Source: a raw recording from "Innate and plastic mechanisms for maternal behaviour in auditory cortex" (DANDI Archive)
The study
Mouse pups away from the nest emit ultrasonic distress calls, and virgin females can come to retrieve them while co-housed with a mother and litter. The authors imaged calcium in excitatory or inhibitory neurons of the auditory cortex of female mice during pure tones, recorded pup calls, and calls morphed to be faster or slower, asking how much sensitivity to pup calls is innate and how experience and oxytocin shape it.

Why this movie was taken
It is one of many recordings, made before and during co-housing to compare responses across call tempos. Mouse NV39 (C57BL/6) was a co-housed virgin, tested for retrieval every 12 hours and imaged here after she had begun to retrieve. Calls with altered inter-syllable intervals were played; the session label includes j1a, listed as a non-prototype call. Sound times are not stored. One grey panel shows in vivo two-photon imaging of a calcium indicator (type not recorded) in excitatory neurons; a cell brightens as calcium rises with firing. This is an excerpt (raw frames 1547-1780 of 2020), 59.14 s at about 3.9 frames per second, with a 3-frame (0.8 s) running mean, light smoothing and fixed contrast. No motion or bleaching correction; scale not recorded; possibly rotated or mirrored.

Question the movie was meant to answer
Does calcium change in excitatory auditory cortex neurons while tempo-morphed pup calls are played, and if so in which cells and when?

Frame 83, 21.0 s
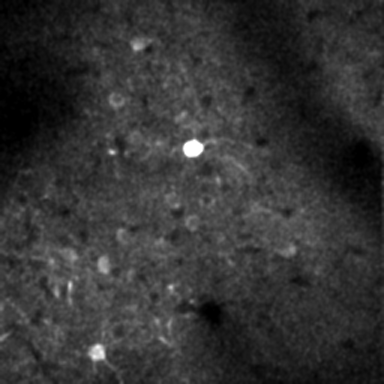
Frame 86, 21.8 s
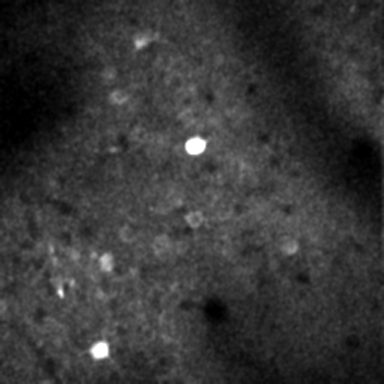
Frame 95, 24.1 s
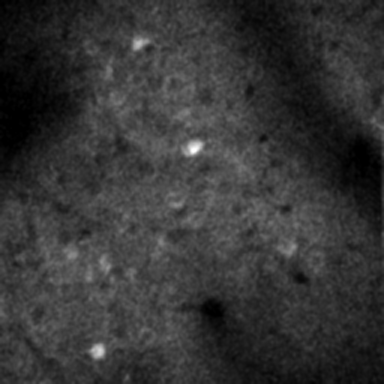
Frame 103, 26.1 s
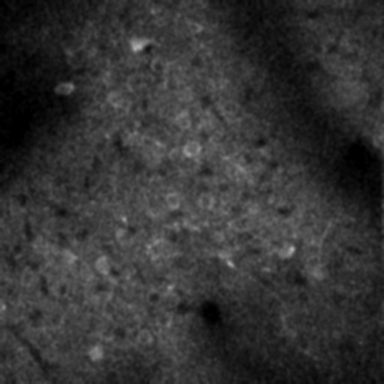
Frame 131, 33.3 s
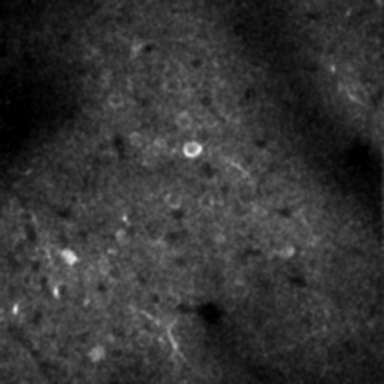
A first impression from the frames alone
The lower-edge neuron's bursts coincide with, and may just precede, small displacements of the brain. Seen: the lower vessel's dark core sits slightly off its usual place at about 21.8-23.6, 39.9-42.2, 52.2-54 and 57-59 s, judged by eye from sampled frames. The lower-edge soma is bright in most of these episodes. Around 21.0 and 51.5 s its soma and process are already lit while the vessel is still near its usual place; the displacement and fullest soma signal come after. Known: movement and arousal modulate auditory cortex, and movement shifts the imaging plane. Inference: this cell may follow movement or arousal rather than pup calls. Counter-evidence: it is dim at 55.6 s despite displacement and moderately bright near 28 and 32 s without it, so the link is incomplete and the plane shift could simply reveal more of the soma.

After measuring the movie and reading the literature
A neuron's bursts overlap brain jolts, only loosely
In a mouse hearing pup calls, one hearing-area neuron brightened at the start of all three large jolts of the brain in one clip, but only two of four in a second clip, and often with no jolt, so a real link can be neither shown nor ruled out.

The test that matters cannot be run: neither movement nor sound times are available, and there is no reference channel. What can be asked is whether one excitatory neuron near the lower edge of an auditory cortex field brightens with displacements of the brain, and whether that is firing.

The brain does move. Five regions, including ones without the cell, give the same displacement. Three bouts exceed 2 px, starting at 21.0, 38.9 and 50.4 s. The field then stays offset, so the burst near 57 s meets a held offset, not a new movement.

The neuron rises within 1 s of all three large onsets (3/3, p=0.030-0.043 at every threshold tried). Among the eight regions with at least three onsets, two reach p<0.05, so corrected for eight this is about 0.27. Six of its nine onsets are elsewhere. In a sister clip of the same cell the count is 2/4 or less (p=0.18 or more), and one of its largest bursts, at 45 s, comes with the brain still.

I first leaned on another count: only 3 of 9 onsets fall inside bouts. A positive control showed this to be weak, because a synthetic cell locked to bout starts also fails it, and a coupled cell with added random bursts escapes detection. Weak coupling would therefore be missed, and I do not claim its absence. A second neuron, at the top, has 7 of 8 onsets in bouts (p=0.017, uncorrected), which speaks for movement-related activity in this field.

Nor is it shown that the cell fires first. At 10% of peak it leads by 0.17 and 0.07 s and lags by 0.5 s; at 50% it leads in all three. But a simultaneous start, with an assumed slow displacement ramp and the 3-frame mean, would already look like a lead of 0.28 and 0.54 s.

Focus change is not the whole story: the soma is bright at 27.9 s with almost no movement, dim at 55.8 s while displaced, and fades from 40 to 42 s with displacement unchanged. Yet the surround changes at three of four late peaks and the display saturates, so amplitudes there should not be trusted.

My inference, held at about even odds, is a busy neuron whose bursts overlap few movements; incomplete movement or arousal coupling is the main rival. If real it is of a known kind: 399 of 6,359 auditory cortex excitatory neurons follow spontaneous whisking with body twitches (PMC13326863). Sounds also trigger twitches, so a common acoustic cause stays open. The record says nothing of movement; the paper was not accessible. The full recordings, with stimulus times and a camera, would decide.

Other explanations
1. Movement or arousal modulation of this cell, incomplete (about 32%). For: 3/3 large onsets, r about 0.6; the top cell (47,137) has 7 of 8 onsets in bouts, p=0.017, uncorrected (about 0.14 for eight cells), p<0.05 at all nine settings; known in auditory cortex (PMC13326863, PMC10499203). Against: 2/4 in the sister clip; the top cell has too few onsets there (1-2) to test. Movement was not recorded.
2. A sound drives both the cell and a body twitch (about 12%). For: sounds were playing and sound-triggered twitches are documented. Not testable without sound times; population onsets show no significant periodicity (8.9 vs 95% null 10.8; sister clip 9.9 vs 12.0).
3. Plane shift reveals more soma, as the whole account (about 5%). For: surround similarity drops from 0.73 to 0.53-0.59 at three of the four late peaks, so focus changes there and amplitudes are unreliable. Against: bright with almost no movement, dim while displaced, surround normal (0.72) at 52.2 s, decay from 40.2 to 42 s while displacement persists.
4. The cell anticipates movement (about 1%): order varies and an apparent lead is expected from the measurement.

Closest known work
PMC13326863 (opened; nearest): two-photon imaging of L2/3 excitatory auditory cortex neurons; 399 of 6,359 (6.3%) modulated by spontaneous whisking that accompanies whole-body twitches; tones also trigger twitches; 40% were excited by spontaneous whisking yet not modulated by sound-triggered whisking. Same: a minority of excitatory cells active around brief movement. Differs: movement, pupil and sound times recorded; pure tones. Left as new: only the setting (co-housed retrieving virgin, pup calls), and only if the link is real.
PMC10499203 (opened): locomotion changes L2/3 excitatory auditory cortex neurons heterogeneously, with raised ongoing activity coding speed. Differs: measured running.
PMC7318612 (opened): locomotion-linked z-motion alters ROI brightness in visual cortex, mainly for small boutons, relatively little for somata; bears on rival 3.
PMC9905016 (abstract only): sound-evoked body movements predict sound-evoked activity in visual cortex; bears on rival 2.
PMC8387235 (opened, keyword passages only): mother-and-virgin co-housing; nothing on this found.

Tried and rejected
Registration driven by the cell itself: rejected, sub-regions without it agree; skimage phase correlation gave matching displacement. Periodicity as stand-in for stimulus times: not significant. Lagged cell-rise vs speed: main r=0.27 at zero lag (p=0.010) and 0.24 (p=0.005) at a -0.51 s shift of motion; sister clip at most 0.14, p=0.09 or more. Population coupling in six movies: mixed signs, median r near 0 in five, -0.15 with displacement in rec_15980978. In-bout onset count: withdrawn as evidence against coupling after its positive control failed. First registration attempt failed on a library argument. Excerpting: two 59 s excerpts give three and four large bouts, so a coincidence could come from the choice of excerpt. Averaging: the 3-frame mean blurs timing and contributes to an apparent lead but does not create bursts or displacement. No projection was used; fixed 8-bit contrast clips the peaks.

